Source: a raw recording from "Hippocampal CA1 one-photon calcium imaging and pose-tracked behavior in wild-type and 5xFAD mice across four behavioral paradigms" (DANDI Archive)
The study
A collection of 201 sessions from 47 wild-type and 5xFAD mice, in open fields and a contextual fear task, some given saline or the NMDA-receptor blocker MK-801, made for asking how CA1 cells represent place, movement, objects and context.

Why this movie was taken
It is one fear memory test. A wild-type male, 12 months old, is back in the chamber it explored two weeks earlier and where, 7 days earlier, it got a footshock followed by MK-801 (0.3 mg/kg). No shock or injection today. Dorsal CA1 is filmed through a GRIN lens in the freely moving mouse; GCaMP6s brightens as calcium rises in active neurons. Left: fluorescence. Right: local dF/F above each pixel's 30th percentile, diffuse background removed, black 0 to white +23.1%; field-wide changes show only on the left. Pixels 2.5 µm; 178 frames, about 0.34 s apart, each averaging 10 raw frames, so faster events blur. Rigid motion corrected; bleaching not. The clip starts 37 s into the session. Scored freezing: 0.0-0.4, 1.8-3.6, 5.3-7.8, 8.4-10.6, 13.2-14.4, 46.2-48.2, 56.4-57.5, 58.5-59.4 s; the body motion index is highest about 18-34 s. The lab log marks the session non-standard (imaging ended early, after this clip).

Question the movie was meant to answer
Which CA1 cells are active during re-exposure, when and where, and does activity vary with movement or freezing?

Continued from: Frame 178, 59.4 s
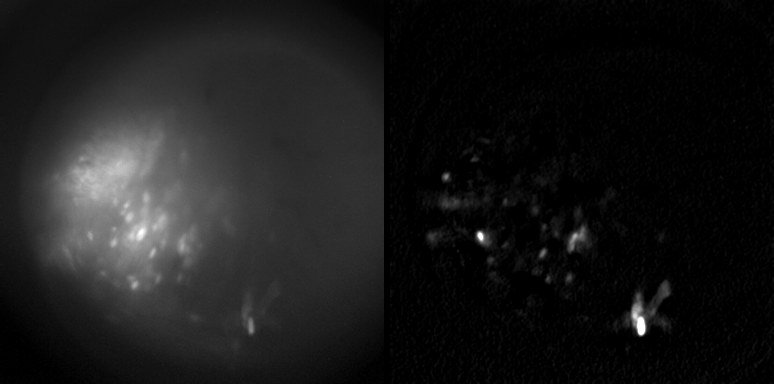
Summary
CA1 pyramidal cells turn CA3 and entorhinal input into sparse firing, held in check by inhibition. Bursts admit calcium that GCaMP6s reports for a second or more. Over this minute, activity passed among small, changing groups of cells, and the same few edge neurons returned repeatedly. At the opposite edge, one branched cell burst at 3.4, 15.8, 19.5 and 58.8 s, and a fan-shaped neighbour at 10.4, 12.4, 31.2, 33.9, 37.9, 40.3 and 45.3 s. At the outer edge, a wedge-shaped source flared at 9.7-12.4, 18.8 and 40.6 s, a pair of bodies at 14.8, 24.5, 27.5 and 28.5 s, and a banded cell at 22.8, 52.0, 55.7 and weakly 58.4 s. The compact cell's neighbour fired at 4.7 and again at 49.0 s. Other large bursts came at 34.2, 36.9 and 55.1 s. Main-cluster somata changed more gradually, rising around 18.8, 30.2, 46 and 56 s, with lulls near 9.1 and 43.6 s. Calcium usually left thin branches before somata. Cell types remain unproven. The discrete bursts and inward-pointing processes favour pyramidal cells seen side-on at the lens edge, because hippocampal interneurons often lack discernible transients [PMC10808551] and another mouse filmed the same way shows a palisade of such cells; some oriens interneurons could still contribute.

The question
Partly answered. The movie shows which sites were active and when: the compact cell (0.0 s), several cluster and outer-edge cells (13.8 s), outer-edge bodies (25.9 s), the large bright soma and both edges (39.6 s), and the opposite-edge burst (59.4 s). Edge cells burst during freezing, mobility and neither; the branched opposite-edge cell alone did so in freezing (3.0 s), low movement just after it (15.4 s) and high mobility (19.1 s). Averaged over 2 s, the main cluster was somewhat brighter when the mouse moved more, highest around 30-38 s (rank correlation about 0.5), while the edges showed no relation; over one minute this could be chance. Cluster somata rose before freezing at 46.2 and 56.4 s but dimmed during the last bout, and mean activity did not differ reliably between freezing and other times. Weak tuning remains possible: bouts are few and short, the sensor is slow, and single-frame displacements affect faint signals. Where in the chamber cells fired cannot be judged without position. In the same field two weeks earlier, on first exposure, probably the same two opposite-edge cells burst, so their activity need not reflect fear memory; MK-801 effects cannot be judged from this mouse.

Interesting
1. The compact cell faded steadily from the start, with a time constant of about 11 s, and was barely above its surroundings in raw fluorescence by 25.9 s. No fresh bursts show on the decline, and neighbouring cells did not fade with it, so bleaching is unlikely. Slow clearance of one large calcium load, dwindling firing or a non-neuronal cell could explain it. The decline is clear; its cause is not. Earlier footage and cell-type labelling would help.

2. Calcium repeatedly retreated from branches toward somata (8.4, 25.2, 37.9, 59.4 s). In the branched opposite-edge cell, two branches fell to roughly a fifth of peak or less within 0.7 s while the soma was still near half, in all four bursts; a thicker branch stayed much closer to the soma. The display limit therefore cannot explain it all. Faster clearance in thin processes is likely, but electrical recording would be needed to exclude longer somatic firing.

3. The lower-cluster cell overlapped opposite-edge bursts, but with no fixed partner or lag: it followed the fan cell by about 0.7 s at 11.1 s, rose with the branched cell at 19.1 s, and preceded the fan cell by about 1 s near 30.2 s. Shared input or overlapping place fields could explain this, but so could chance. Demixed traces from longer sessions, compared with shuffled data and controlled for position and speed, would test for excess coincidence.

